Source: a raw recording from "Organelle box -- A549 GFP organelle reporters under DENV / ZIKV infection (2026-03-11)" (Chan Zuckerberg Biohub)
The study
Live A549 human lung adenocarcinoma cells, each well carrying one GFP-tagged organelle marker, were imaged in 3D every 6 h on a spinning-disk confocal: two uninfected replicate wells, one with Dengue virus and one with Zika virus. The collection allows organelles to be compared across these conditions.

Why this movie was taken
It is one of 9 fields from the Zika well (D1) for this marker; it was not chosen for what it shows. Left panel: GFP-tagged MAP1LC3B, a marker for autophagosomes, in grey. Right panel: label-free phase of the same field, one plane, reconstructed from brightfield. Four frames, at 0, 6, 12 and 18 h after the first frame; filming began a few hours after virus was added, dose not given. Scale 0.353 µm per pixel. GFP is a maximum projection that may not span the full cell depth, shown reduced in size with gamma 0.7 and fixed contrast; the brightest parts can saturate. No correction for bleaching, drift or focus was added. No channel shows which cells are infected, and cells can move, divide or detach unseen between frames. Fields of one well may overlap and are not independent replicates.

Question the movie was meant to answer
In a well given Zika virus, do the GFP-MAP1LC3B signal and the cells' number, shape and position change over 18 h, and if so how, compared with uninfected and Dengue wells?

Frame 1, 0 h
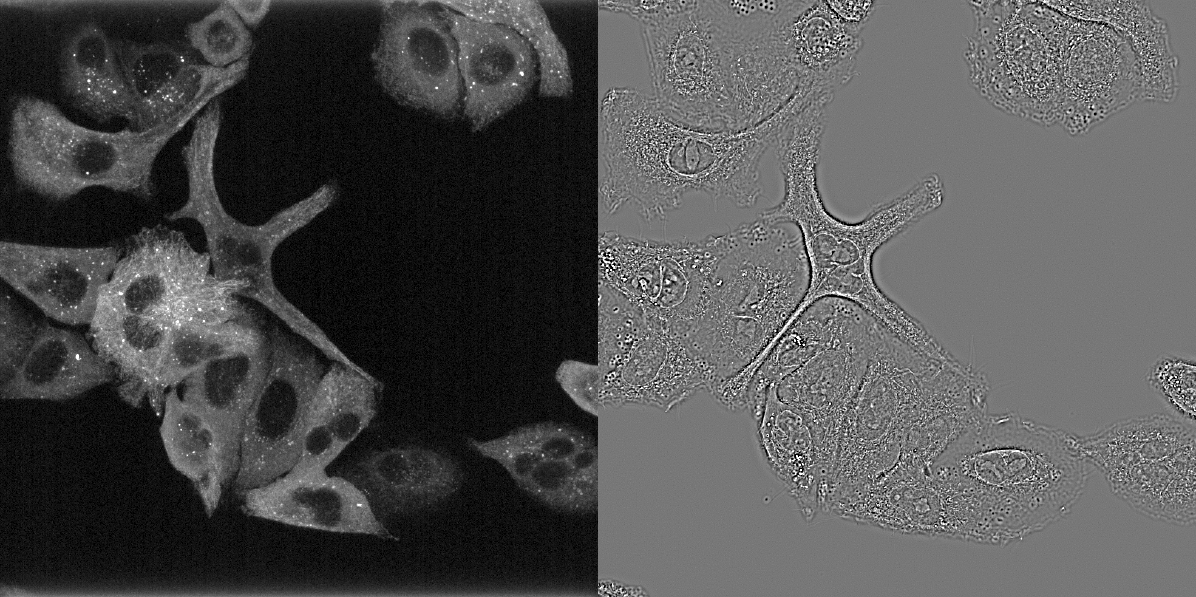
These A549 lung epithelial cells report autophagy through GFP-MAP1LC3B. LC3B is normally mostly soluble in the cytoplasm. When autophagy starts, it is attached to lipid on forming autophagosome membranes and gathers into puncta, which later fuse with lysosomes. A punctum count therefore reflects both formation and clearance, and more puncta can mean faster initiation or blocked degradation. Zika replicates on remodelled ER, and in other cell types it has been reported both to induce autophagy [PMC5977252] and to disable selective ER-phagy [PMC13392929]. The experiment asks whether this balance, and cell survival, shift over 18 h.

At this first time point the cells look intact: most lie flat and spread in islands, one stretches long arms between neighbours, a few at the field edges are compact, and none is clearly collapsing. Most LC3B is diffuse, with nuclei darker than the cytoplasm, and scattered puncta suggest modest ongoing autophagy. Puncta vary from cell to cell, clustering near the nucleus in some and sparse in others. One bright cell, apparently binucleate, also carries LC3B along fine filaments that fan toward its ragged edge. These are probably microtubules, which LC3 is known to bind [PMC2843706], so they should not be counted as autophagosomes. Another cell already holds about four nucleus-like compartments. Without an infection marker or a pre-virus frame, none of this variation can yet be assigned to Zika.

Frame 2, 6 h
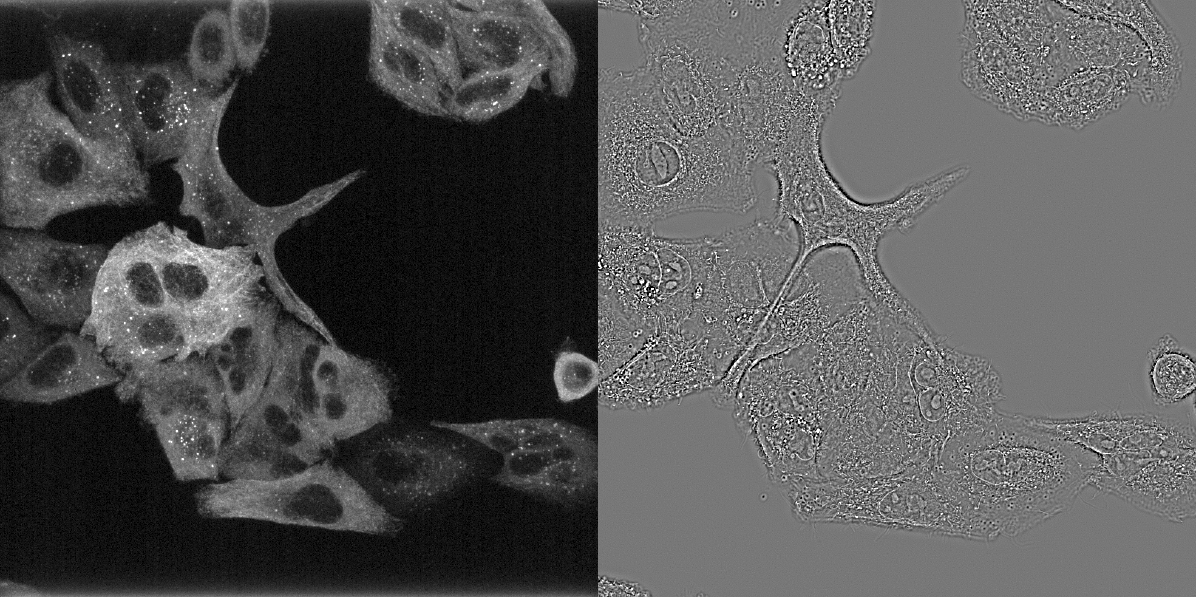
The cells keep crawling and reshaping as living epithelial cells do, with no sign yet of Zika-driven death: most remain spread and attached. The bright cell at the field edge is compact but has an intact nucleus, and a domed pair at the top edge stays as compact as before. The island in the upper corner now shows about four nuclei, most of them smaller, where two were clear, so its cells probably divided unseen, although movement in from outside the field could also explain this. Below the brightest cell, where cells had single smooth oval nuclei, several nuclei now look lobed or split into small compartments. Uneven nuclear reassembly after mitosis or squeezing by neighbours could do this, and some compartments may be vacuoles.

Autophagy still differs between cells. The stretched cell has moved its nucleus about 20 µm along a broadening arm and carries roughly half as many LC3B puncta again as before, while a neighbour keeps its cluster beside the nucleus. Either faster autophagosome formation or slower lysosomal clearance could explain the added puncta, and infection is only one possible cause. The brightest cell has a smoother margin but keeps its LC3B filaments. Three nuclei now lie within its outline; the third probably belongs to the neighbour that was tucked against it at 0 h, now overlapping it.

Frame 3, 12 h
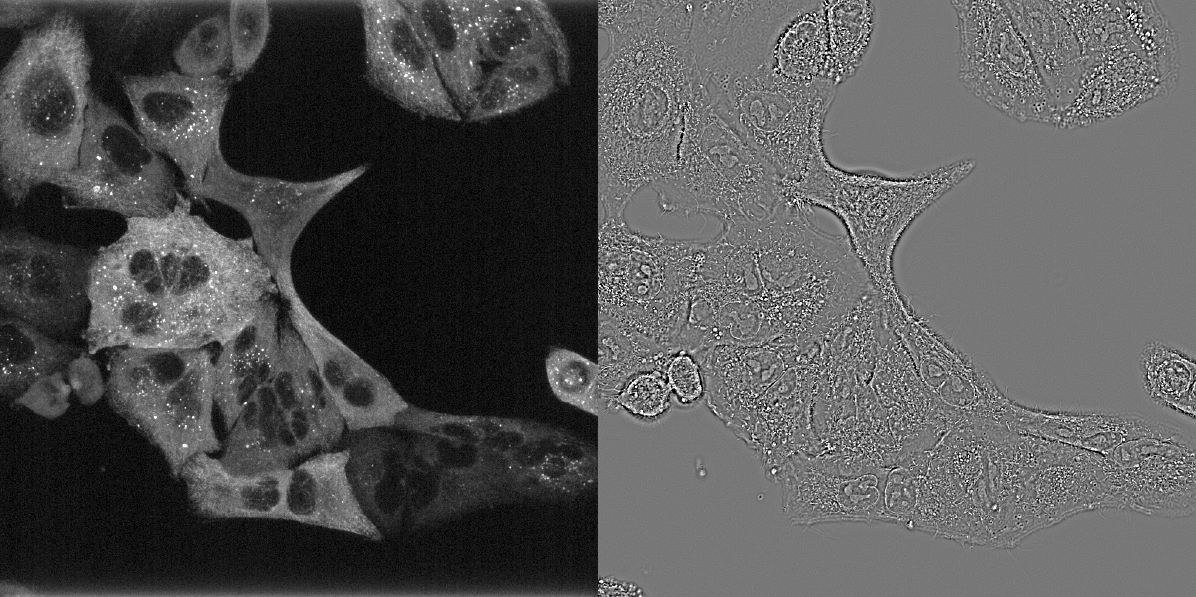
The autophagy machinery is now more punctate in several cells. The brightest cell and the upper-corner island show it clearly: distinct LC3B puncta are about 1.5 times as many as 6 h earlier in each. The brightest cell's filaments have become less distinct. LC3B may have moved from the soluble pool onto autophagosomes, but rearranged microtubules would blur the filaments too, and stalled lysosomal clearance would also add puncta. The stretched cell has gone the other way. It has withdrawn the arm that lay across the brightest cell and keeps only a small group of puncta where its arms meet.

The cells are also dividing. Where a flat cell lay, two small round cells now touch, with LC3B concentrated at the facing points of contact, as expected for daughters still joined by a midbody. They have almost no other puncta, which fits other work showing that autophagosome formation is repressed during mitosis [PMC7138195]. The lowest cell of the central island and the dim cell beside it each show two nuclei where one was, and the dim cell has fewer puncta than before, so both have probably just divided.

The brightest cell's upper two nuclei now look like several lobes parted by LC3B-containing strands, and the cells below it hold a crowd of nucleus-like compartments. Uninfected wells contain similarly lobed and multiple nuclei, so this is no sign of infection by itself. Uneven nuclear reassembly after mitosis or deformation by the cytoskeleton could explain it, and some may be vacuoles or overlapping cells. Most cells remain spread, so there is still no widespread death.

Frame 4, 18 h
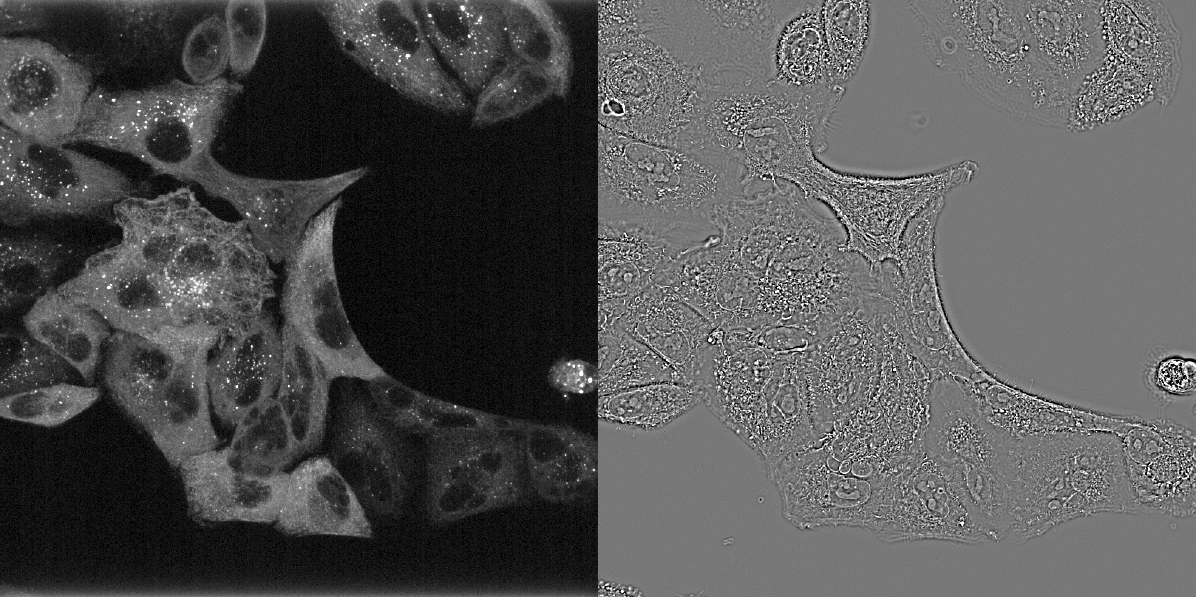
Autophagosomes are gathering near nuclei and becoming more numerous in some cells. In the brightest cell, scattered LC3B puncta now form a dense cluster between the nuclei, probably because dynein carried them along microtubules toward the centrosome, where lysosomes concentrate [PMC4906411]. Two cells above it also gained puncta, one of them by about 1.7-fold since 12 h, while the upper-corner island lost some and several neighbours changed little. Faster formation and stalled clearance remain indistinguishable.

The brightest cell's diffuse LC3B has fallen by about a quarter, and filaments stand out again at its ragged edge even as puncta persist. They now form a curved mesh rather than a straight fan, so they could be bent microtubules or membrane folds in a thin margin. Loss of filaments is therefore not the price of making puncta. Its nuclei look rounder, making the lobing more likely a passing deformation, but the cells below still hold crowded nucleus-like compartments.

The two rounded cells have become two flat, spread cells, which confirms division. The lowest cell of the central island and its dim neighbour have each given way to two cells, and puncta have returned in the dim ones. The compact cell at the field edge has shrunk to about half its 12 h area within the field and rounded up. It has lost a clear nucleus and holds large LC3B-bright bodies, so it is more probably dying than dividing, since a mitotic cell in the Dengue well kept LC3B smooth and diffuse. Most cells remain attached, so no widespread death appears by 18 h. The LC3B changes cannot be assigned to Zika without knowing which cells are infected.

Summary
Autophagy in these A549 cells depends on LC3B moving from a soluble cytoplasmic pool onto autophagosomes, which lysosomes then clear. Puncta report the balance between formation and clearance, not the rate of either.

At 0 h most LC3B was diffuse, with scattered puncta that varied between cells. By 6 h the stretched cell had gained some, but the gain did not last. From 12 to 18 h puncta increased in the brightest cell, where they gathered between the nuclei, probably by dynein-driven transport, and in some cells above it. The upper-corner island peaked at 12 h and then fell. Other neighbours stayed mostly diffuse, so the response was cell-specific.

The cells also migrated, reshaped and proliferated. A touching round pair at 12 h, almost free of puncta, became two flat cells at 18 h. The lowest cell of the central island and the dim cell beside it each went from one nucleus at 6 h to two at 12 h and two cells at 18 h. One compact edge cell ended shrunken, rounded and filled with LC3B-bright bodies, and was probably dying; a domed pair at the top edge stayed compact throughout. Most cells remained attached.

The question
Partly. Distinct puncta per cell area held level from 0 to 6 h, then rose by about a quarter by 18 h, and the brightest puncta nearly doubled, in a subset of cells. Cell-covered area grew from about 40% to 50% of the field. Cell number probably rose through division, although entry and exit prevent a firm count. There was no widespread rounding or loss by 18 h, in line with other work in which Zika at low dose did not reduce wild-type A549 coverage over six days [PMC7349056].

In comparison, the same count in three uninfected fields ended below its start and in one Dengue field rose by about a tenth. A second Zika field peaked at 12 h and fell back, and it contained several rounded, dying cells. Punctum densities overlapped between conditions, and the uninfected fields also filled in further. With one Zika and one Dengue well and no infection marker, the rise cannot be assigned to Zika rather than crowding, nutrient use, GFP-LC3B level or which cells lie in view. It also cannot separate induced autophagy from blocked clearance.

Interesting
1. Several cells contain crowded or lobed nuclei, already at 0 h and clearest below the brightest cell at 12 h. Uninfected wells show the same; in one, two cells with lobed nuclei replaced a large cell with a single round nucleus within 6 h. Mitotic errors or normal post-mitotic lobing in this cancer line are therefore favoured over a Zika effect. Confidence is high that dark compartments exist, moderate that many are nuclei. Test: DNA and lamin labels with viral E protein staining.

2. The brightest cell carries LC3B filaments that fan outward at 0 h, blur at 12 h and return as a curved mesh at 18 h beside its punctum cluster. Filament-bearing cells also appear in the Dengue and uninfected wells, so infection is not needed. High GFP-LC3B may decorate microtubules, though membrane folds could also look filamentous. Confidence is moderate. Test: tubulin co-labelling, nocodazole and a lipidation-deficient LC3B mutant.

3. The outer cells gradually form a smooth concave margin by 12–18 h, although the cell contacts along it change. An uninfected field forms similar margins, so shared actomyosin tension in a growing sheet could shape it. Confidence is moderate for the shape, low for the mechanism. Test: actin and myosin imaging, laser cutting, and blebbistatin.

